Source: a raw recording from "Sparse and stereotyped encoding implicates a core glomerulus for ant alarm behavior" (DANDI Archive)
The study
The authors image odour-evoked calcium signals in the antennal lobe, the brain's first smell centre, of living clonal raider ants (Ooceraea biroi). They ask how alarm pheromones are represented across glomeruli and how alike this is between individuals.

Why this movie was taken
It is one of many recordings with alarm pheromones, general odorants or paraffin oil (negative control); here the general odorant ethanol (48%). The ant is a 60-day-old worker with ie1-DsRed, ObirOrco-QF2 and 15xQUAS-GCaMP6s; GCaMP6s in olfactory sensory neuron axons brightens as calcium rises. Right antennal lobe, two-photon; up is lateral, right is anterior, though the picture may be rotated or mirrored. Left: fluorescence, dim planes brightened. Right: rise over the first two volumes, black 0% or less to white +150%; falls are not shown. Both are maximum projections of 8 of 33 planes (35-140 µm deep, 15 µm apart), so depth is lost. 40 volumes, about 1.2 s apart, 0-47.18 s; ethanol at 2.3-7.3 s; 0.385 µm per pixel. Sideways shifts were corrected, but not depth drift or bleaching; movement can cause speckle, patches or bright edges on the right. The recording was not chosen for what it shows and may be uneventful.

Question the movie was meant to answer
Does calcium in the sensory axons change around the ethanol pulse, and if so where, when and for how long?

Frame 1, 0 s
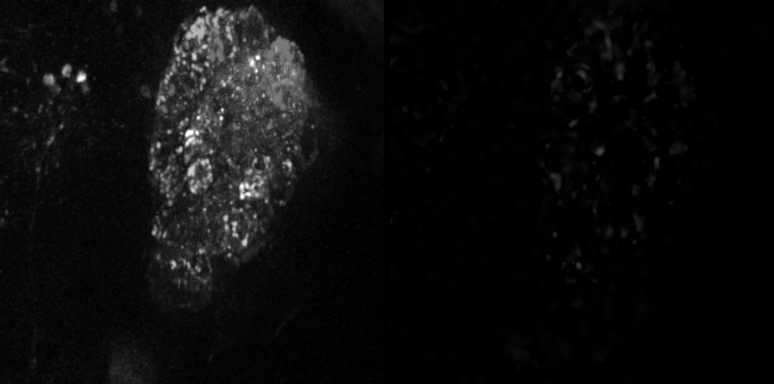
The antennal lobe is at rest before the ethanol pulse, its sensory axons carrying only baseline calcium. Olfactory sensory neurons have their cell bodies in the antenna and send axons into this lobe. In insects generally, axons sharing a receptor converge on the same glomerulus, a ball of neuropil where they synapse onto projection neurons and local interneurons; clonal raider ants have around 500 glomeruli. Odour binding opens channels formed by an odorant receptor and Orco, the neuron fires, and calcium enters its terminals. GCaMP6s, driven through Orco, reports that presynaptic input, not the projection neurons' output.

The labelled axons fill an oval lobe packed with rounded glomeruli and bright puncta, probably terminals or axon swellings. Some glomeruli are brighter than others, which may reflect reporter level or axon density as much as resting calcium. A few bright bodies outside the lobe could be cell bodies, but their identity is unclear.

The rise map holds only faint, scattered flecks and edges, with no whole glomerulus lit. As this volume is half of its own baseline, these are probably noise or slight movement. Ethanol at 2.3 s will test whether this general odorant recruits a few glomeruli, many or none, and how long calcium stays raised.

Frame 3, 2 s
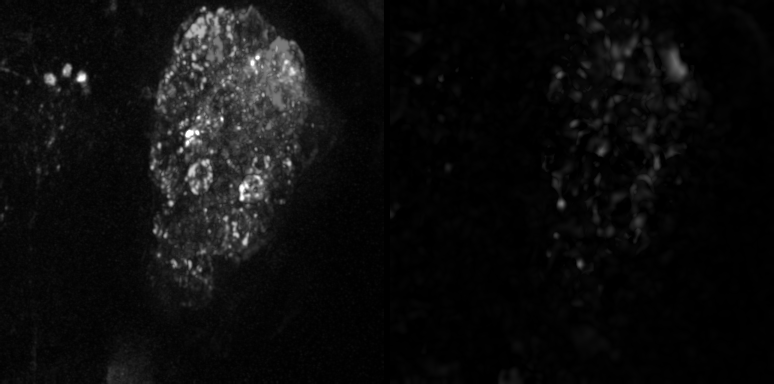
The antennal lobe has probably shifted in depth just as the ethanol pulse begins, and its sensory axons have hardly had time to respond. The pulse opens at 2.3 s and this volume falls at about 2.4 s, so vapour has had little time to reach the antenna, cross the sensillum lymph and open receptor–Orco channels. In another recording of this ant, 3-hexanone on the same schedule raised axonal calcium only from about 4.8 s.

The strongest rise, about 30%, is a compact, roughly glomerulus-sized patch at the lobe margin, within the smooth, bright neuropil there. It was absent from the two earlier volumes, and GCaMP6s has brightened in the matching region. Calcium entering terminals that share a receptor could look like this, but the early onset argues against ethanol as its cause.

Elsewhere the faint patches are more numerous, many at positions seen at 0 s. A bright glomerulus farther inside the lobe has changed from clumped to ring-like and gained a faint crescent, and the pattern of puncta across the lobe differs markedly from that at 1.2 s. The two baseline volumes already differed from each other, so rises are measured against a blend of two tissue positions. An onset near 4.8 s, held through the pulse, would be better evidence of odour input.

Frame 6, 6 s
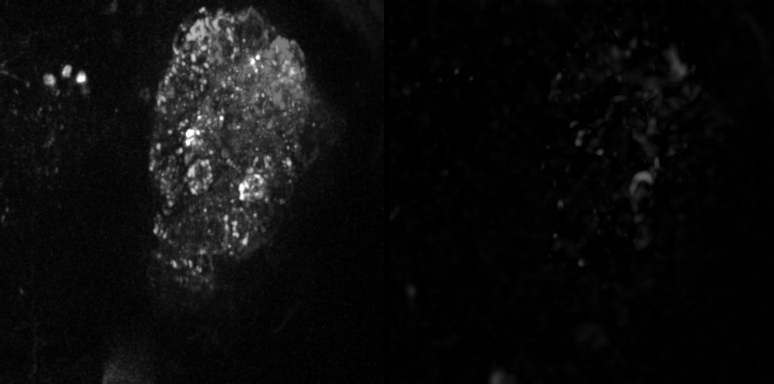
The sensory axons show no broad recruitment by ethanol, but one bright glomerulus now holds a modest rise. The marginal patch stayed near 30% at 3.6 s, peaked at about 45% at 4.8 s, then fell to about 15% by 6 s, although the pulse lasts until 7.3 s. A brief calcium rise that adapts could do this: in insect sensory neurons generally, firing often peaks early and then declines. But it began too early for the odour, and many scattered flecks faded in the same volume, which favours a shared cause such as a small depth shift, perhaps from breathing, gut or muscle movement. The patch is therefore a weak candidate for odour-evoked input.

The bright, clumped glomerulus farther inside the lobe behaves differently. Its crescent strengthens from about 12% at 2.4 s to about 26% at 6 s just as the flecks collapse, and the labelled terminals over the whole glomerulus are roughly 10% brighter than at baseline. Weak ethanol input would fit this timing, and the rim does not rule it out, because in another ant glomeruli brightened as rings during ethanol. Displacement remains possible, since the crescent first appeared when this glomerulus changed shape. A curved band of neuropil beside it at 3.6 s had nearly faded by 6 s.

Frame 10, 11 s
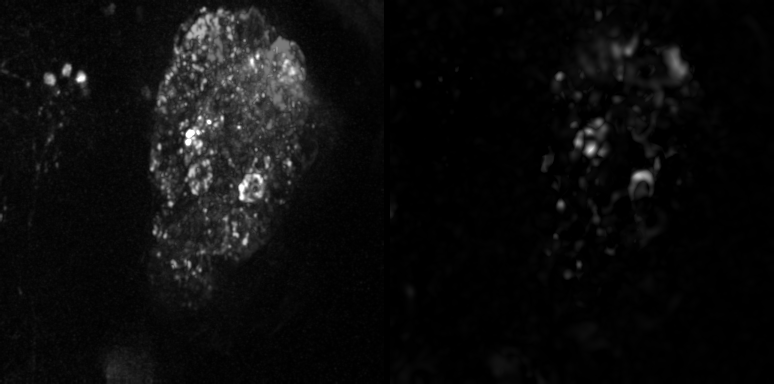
One bright glomerulus stays raised past the end of ethanol at 7.3 s and is the best candidate for weak odour input, but a jump at 11 s shows how easily tissue movement can imitate calcium. Its crescent holds at about 15–23% from 7 to 10 s, while the marginal patch vanishes at 8 s and returns at 10 s, so the two do not simply share one cause. The curved band of neuropil beside it builds up again, peaks at about 16% at 8 s and is nearly gone by 11 s. Calcium in neighbouring terminals could do this, or a glomerular border entering the imaged planes.

At 11 s, about 3.6 s after ethanol ends, the marginal patch, the neuropil near it and the crescent all strengthen within one volume, the crescent to about 50%. The crescent's glomerulus turns from clumped to ring-like again, as at 2 s, and fine processes outside the lobe change appearance, suggesting a depth shift.

A glomerulus-sized cluster of terminals deeper in the lobe, meaning away from that margin, gained spots gradually from 6 s before the jump. Lingering ethanol or spontaneous firing could raise calcium there, but its puncta may simply have moved into the imaged planes. A smooth decay, unlinked to the other patches, would favour calcium in either place.

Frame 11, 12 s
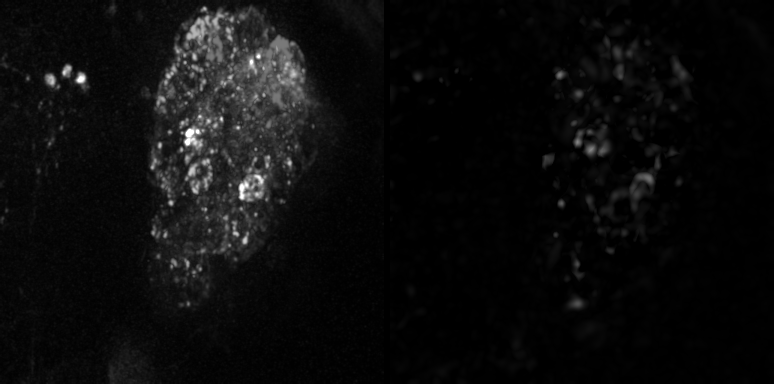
The jump at 11 s is reversing across the lobe within one volume, about 5 s after ethanol ended, which fits tissue settling back better than odour input ending. The marginal patch has lost most of its rise, the neuropil near it has faded and the crescent has dimmed, all together. The crescent's glomerulus has also become more clumped again, so its shape has changed along with its brightness. Yet the crescent has only returned to the 25% or so it showed at 6 to 7 s, and the whole glomerulus stays a little brighter than at baseline, so the slower rise there outlasts the jump. The curved band beside it, nearly gone at 11 s, is back as a faint outline, more like displaced glomerular borders than calcium filling a whole glomerulus.

The deeper cluster of terminals dimmed in the same volume, so it fails the test of a decay unlinked to the other patches. Yet it keeps much of its rise, in largely the same spots, while the marginal patch nearly vanished. A small calcium rise there, added to the movement, is still possible: GCaMP6s signals can take a second or more to fall. Its slow start at 6 s, during the pulse, leaves any link to ethanol uncertain.

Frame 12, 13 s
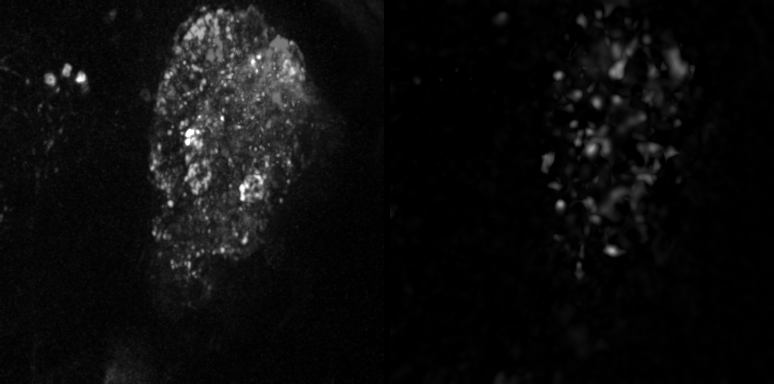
The antennal lobe has probably moved again, about 6 s after ethanol ended, so this broad rise is poor evidence for odour input. Small patches have strengthened across most of the lobe within one volume, including the smooth marginal neuropil, yet few fill a whole glomerulus. Meanwhile, the narrow end of the lobe has dimmed and lost many puncta, and a raised patch beyond it has gone. Terminals entering the imaged planes in one region while leaving them in another would explain this better than calcium entry through many unrelated receptors.

The bright, clumped glomerulus has changed shape: its crescent is shorter but still raised by about 24%, the curved band beside it has strengthened, and the glomerulus as a whole has lost about half of its extra brightness. That loss, while most of the lobe brightens, could be a weak odour response decaying, but the change of shape makes displacement an equal explanation. The deeper cluster of terminals is still raised, but its several spots have become one main spot beside a curved band; this rearrangement weakens the case for calcium there, without excluding a small rise. The settling inferred at 12 s was therefore only a brief, partial return.

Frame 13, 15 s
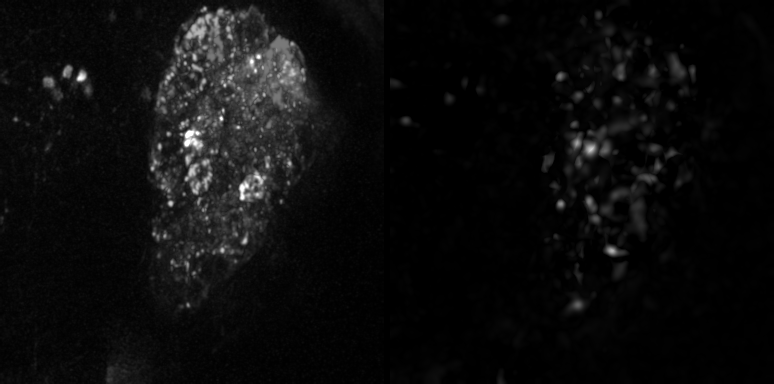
The antennal lobe has probably shifted back part of the way, about 7 s after ethanol ended, with no new broad input from the sensory axons. Terminals reappear at the lobe's narrow end and the raised patch beyond it returns, while many patches elsewhere, including the marginal one, fade. This undoes much of the change at 13 s, as expected if the same terminals leave and re-enter the imaged planes. Outside the lobe, one bright body has dimmed and fainter ones have appeared nearby, so the shift probably extends beyond the neuropil.

The deeper cluster of terminals is the exception: its main spot has strengthened and neighbouring spots have regained their rise while most of the lobe dims. That modestly revives the case for local calcium entry, perhaps spontaneous or delayed. But its curved band has broken up and it adjoins some of the brightest puncta, where slight displacement could mimic a rise, so a link to ethanol remains unproven.

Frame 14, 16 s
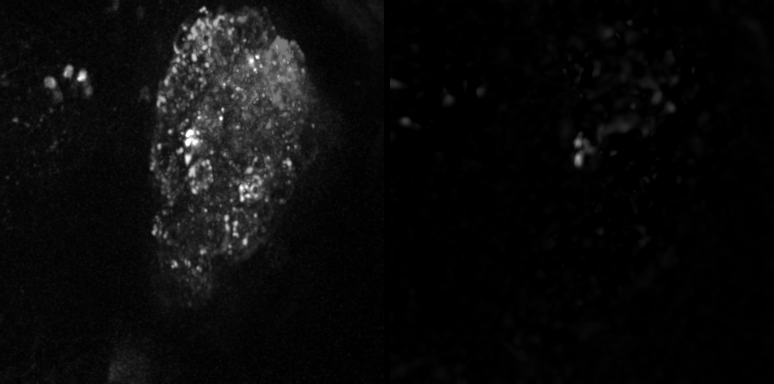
The antennal lobe has probably settled close to one of its baseline positions, about 8 to 9 s after ethanol ended, and nearly all of the apparent input has disappeared with it. Scattered rises collapse across the lobe within one volume, including the marginal patch and the one beyond the narrow end, while the bright, clumped glomerulus loses its open, ring-like form. Its crescent and the curved band, raised in some degree since 2 s, vanish at the same moment. Calcium clearing from unrelated axons would be unlikely to end so synchronously, so displacement best explains most of these rises. Any weak ethanol response in that glomerulus would be hidden by the shift, and its true decay cannot be followed.

The deeper cluster of terminals loses its main spot too, which undercuts the modest revival I gave it at 15 s. Its lower spot does the opposite, doubling to about 55%, as expected if terminals were exchanged between imaged planes. It and an upper neighbour lie on or beside some of the brightest puncta, where a small residual shift could mimic calcium entry. A faint, smooth band nearby also persists; weak calcium in glomerular neuropil is possible, but nothing links it to the ethanol pulse.

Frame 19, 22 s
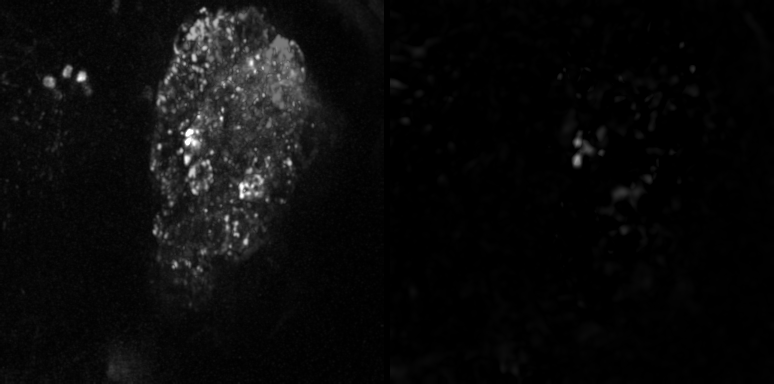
The sensory axons show no new broad input between 9 and 15 s after ethanol ended, but one small group of terminals stays raised. The deeper cluster keeps the same few spots at nearly constant strength in every volume, while patches elsewhere flicker, so its rise is not merely part of that brief movement. Sustained firing of a few axons could hold calcium up this way. However, a finished odour response should be decaying by now, and the spots lie on or beside some of the brightest puncta, so a small lasting depth offset could look the same.

The smooth band I considered as weak calcium fades at 17 s, returns at 19 s and fades again, in step with patches outside the lobe; movement is now its likelier cause. The bright, clumped glomerulus gains a faint patch at 18, 19 and 22 s but not at 21 s, which again suggests jitter rather than maintained input.

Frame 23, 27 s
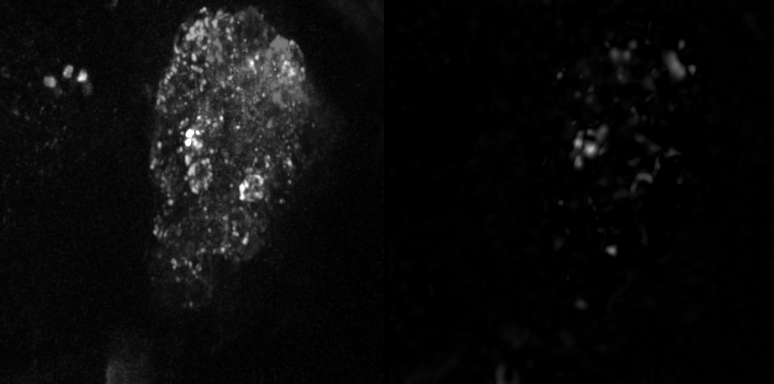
The antennal lobe has probably shifted in depth again, so the rises 16 to 19 s after ethanol ended are poor evidence for odour input. The crescent returns at 24 s, nearly vanishes at 25 s and reappears at 27 s, and its glomerulus looks ring-like at 27 s, as in earlier shifts.

The deeper cluster of terminals is less steady than I judged at 22 s. Its central spot strengthens, dims and strengthens with the crescent, and at 24 s it gains while a neighbouring spot fades, as if terminals were exchanged between planes. Two spots persist, so weak sustained calcium remains possible.

The marginal patch builds from 23 to 24 s and holds through 27 s, even when the crescent fades, and puncta brighten in the matching neuropil. Spontaneous firing of one axon group could do this, as could a lasting local displacement. Its return long after the pulse further weakens its early rise as an ethanol response.

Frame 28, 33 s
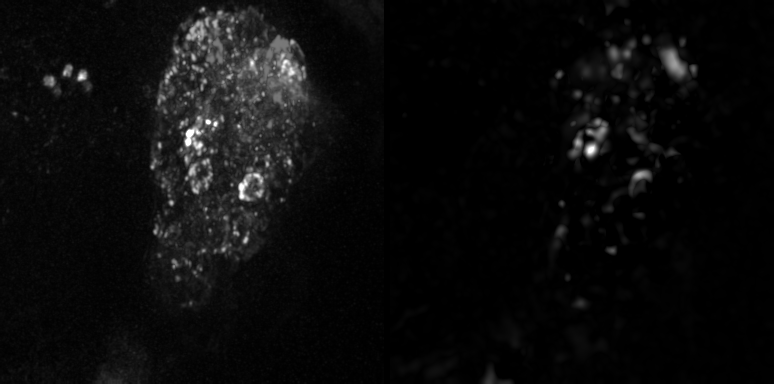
The antennal lobe has probably shifted in depth again, 21 to 25 s after ethanol ended, so these late rises say little about odour input. The crescent fades through 29 s, jumps at 30 s, weakens at 31 s and strengthens at 33 s, when its glomerulus forms a clear open ring. The deeper cluster follows it: its central spot dims by 29 s and brightens sharply at 30 s as a lower neighbour fades, repeating the exchange seen at 24 s. Bright puncta appear beside the cluster at 30 s and again at 33 s, as if terminals were entering the imaged planes.

The marginal patch is steadier: it holds at about 22% through 29 s, then climbs to about 50% by 31–33 s while the crescent fluctuates. Its climb starts in the same volume as the crescent's jump, and the neuropil near it rises too. Sustained spontaneous input to that axon group is possible, but slow drift of bright marginal neuropil into view is at least as likely. Such late growth would be hard to explain by a five-second ethanol pulse.

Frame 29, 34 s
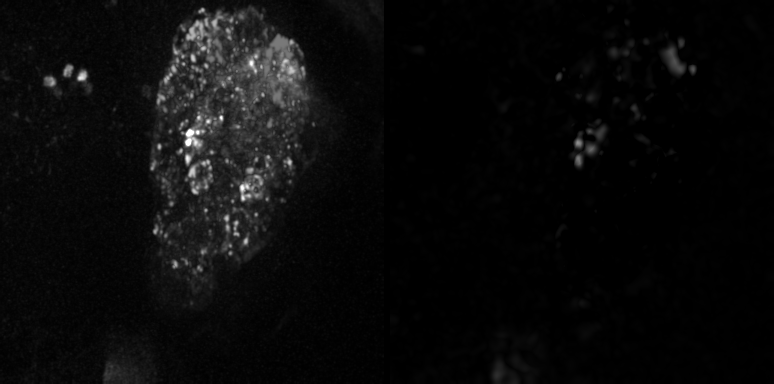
The antennal lobe has probably moved back toward its baseline depth, about 27 s after ethanol ended, taking most of the apparent sensory input with it. Within one volume the crescent vanishes and its glomerulus changes from an open ring to a clump, while scattered patches fade across the lobe. Tissue beyond the narrow end brightens at the same time, so the shift is not confined to the neuropil.

The deeper cluster of terminals again exchanges spots: its central spot dims sharply as the lower neighbour strengthens, reversing the change at 30 s. Calcium leaving one set of axons just as it enters the next is possible, but terminals swapping between imaged planes is simpler.

The marginal patch now dims with the rest, so it is less independent than I suggested at 33 s. It keeps its shape and part of its rise, which leaves room for weak spontaneous calcium or a lasting local displacement, but not a timed ethanol response.

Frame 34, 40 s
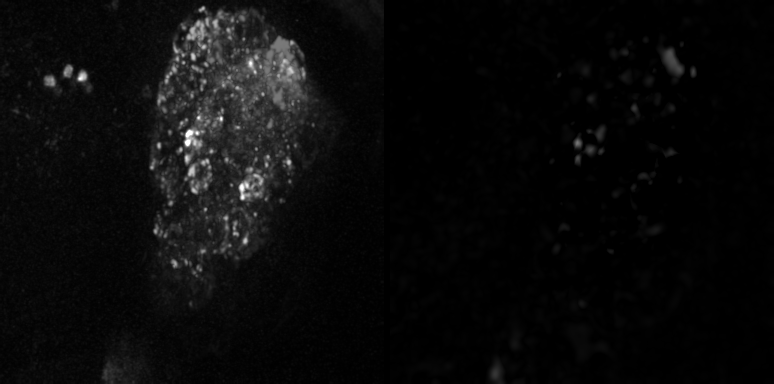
The antennal lobe is probably still moving in and out of its baseline depth, with no new lasting sensory input 28 to 33 s after ethanol ended. The marginal patch nearly vanishes at 36 s, flickers faintly at 38–39 s and returns strongly at 40 s. The deeper cluster's central spot follows a similar course, and small patches elsewhere also return at 40 s. Separate axon groups could fire together, but shared displacement is simpler. This corrects my view at 33 s that the marginal patch behaves independently; the steady rise then probably reflected a held position.

Two spots of the deeper cluster persist even at 36 s, when most other rises are gone. The lower one then dims by 40 s as the central one regains strength, the familiar exchange. Weak sustained calcium in these terminals remains possible, but they overlie some of the brightest puncta. A smooth band near the bright, clumped glomerulus at 38 s largely fades by 39 s, too briefly to show maintained input.

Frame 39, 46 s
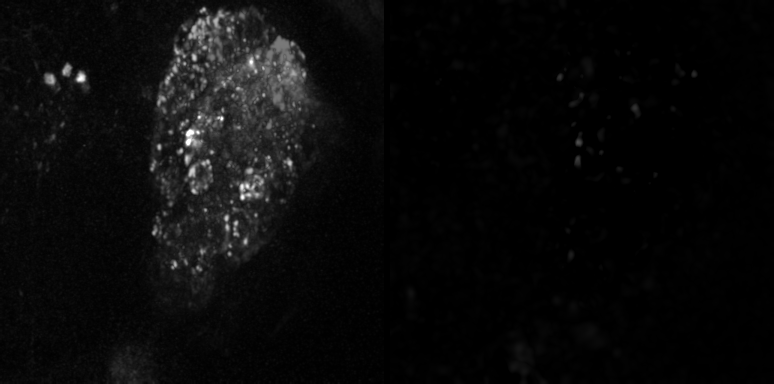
The antennal lobe has probably jumped once more and settled back near its baseline depth, 34 to 39 s after ethanol ended, without lasting sensory input. At 41 s the marginal patch, the deeper cluster's central spot and the crescent strengthen together, and the crescent's glomerulus forms an open ring. By 42 s all have faded and that glomerulus is clumped again. Such a synchronous collapse within one volume, with a change of shape, fits tissue displacement better than calcium clearing from separate axon groups.

By 46 s the marginal patch is almost gone, while two small spots of the deeper cluster persist at about 15%, well below the 40–55% they held at 16–22 s. Slowly clearing calcium could fade like this, but so could gradual drift or bleaching; their position on bright puncta and the lower spot's jump at 16 s give no firm link to the pulse.

The recording is nearly over with no secure ethanol response. Weak input, glomeruli between the displayed planes, or neurons lacking Orco could still have been missed.

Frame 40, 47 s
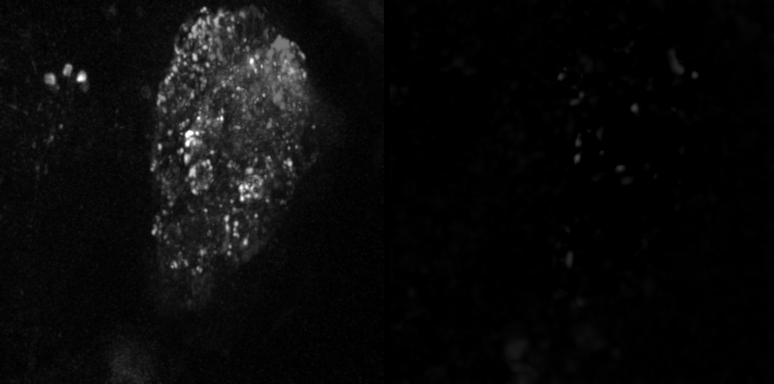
The antennal lobe barely changes in the last volume, about 40 s after ethanol ended, and the recording closes without a secure odour response. The marginal patch returns only faintly, at about 6%, and the bright, clumped glomerulus keeps its shape. A trace of calcium entry or a very small depth change could each explain this. The deeper cluster keeps its two small spots on or beside bright puncta, neither of which can be tied to the pulse.

Over the whole movie, the bright, clumped glomerulus came closest to a response: it was roughly 10% brighter than baseline from about 5 to 12 s, then dimmed. Its crescent started at 2.4 s, before odour was likely to act, vanished with a lobe-wide shift at 16 s and came back with later shifts, and another ethanol recording from this ant showed no comparable rise there during the pulse. In other work on this ant, a glomerulus had to respond in at least two trials to be counted (PMC11265976). By contrast, 3-hexanone lit large parts of this ant's lobe strongly, so these axons can report a strong odour. Ethanol therefore evoked no broad or secure calcium rise in the displayed planes; weak input, or inhibition, which this map cannot show, could have been missed.

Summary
Olfactory sensory neurons send axons from the antenna into the antennal lobe, where, in insects generally, those sharing a receptor converge on one glomerulus. Firing lets calcium into their terminals, so GCaMP6s reports input to the lobe rather than its output.

At 0 s the axons showed only baseline signal, but the lobe shifted in depth between 1 and 2 s. A glomerulus-sized marginal patch rose with that shift at 2.4 s, too early for the odour, peaked at 5 s and had largely faded by 6 s. One bright glomerulus farther inside the lobe gained a crescent that stayed raised from 2 to 15 s, and its terminals were roughly 10% brighter from about 5 to 12 s. From 11 to 15 s many regions rose and fell together, and by 16 s most rises, including the crescent, had collapsed with another shift. Similar jumps followed at about 24, 30–33 and 41 s, with returns toward baseline at 34 and 42 s. A deeper cluster of terminals gained spots from 6 s and kept two of them, fading, to 47 s.

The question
The movie answers this only partly: it shows no broad or secure ethanol-evoked calcium rise in the displayed planes. The best candidate is the bright glomerulus with the crescent. It held a small rise from about 5 to 12 s while the marginal patch came and went, but its onset and end coincide with depth shifts, similar rises returned at 30, 33 and 41 s, and another ethanol recording from the same ant did not repeat it during the pulse. The marginal patch began too early and returned long after ethanol, as at 34 s. The deeper cluster's spots exchanged with movement at 16, 24, 30 and 34 s. This ant's axons responded strongly to 3-hexanone, with onset near 4.8 s, so a strong ethanol response should have been visible. Weak input, inhibition, undisplayed glomeruli and Orco-negative neurons remain untested.

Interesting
1. The bright glomerulus looks clumped at 0 s and ring-like at 11 and 33 s. Its labelled terminals may form a shell around a less innervated core, an arrangement reported in some insect glomeruli. Moderate confidence in the shape change, low in the anatomy; test with finer depth sampling and a synaptic counterstain.

2. The neuropil at one margin is smooth, while most of the lobe is punctate. Its axons may have finer or denser terminals, or express more reporter. The contrast is clear, its cause uncertain; high-resolution imaging of membrane and presynaptic markers could separate these.

3. The tissue jumps intermittently, and the two largest changes came just before odour could act, at 2 s, and well after the pulse, at 16 s. Muscle, gut or circulatory movement could displace the brain; nothing here ties the jumps to ethanol, and another ethanol recording of this ant also jumped late, at about 18, 25 and 36 s. Moderately confident of movement; compare repeated ethanol and paraffin-oil trials, using a calcium-insensitive reference label and simultaneous video of the ant.

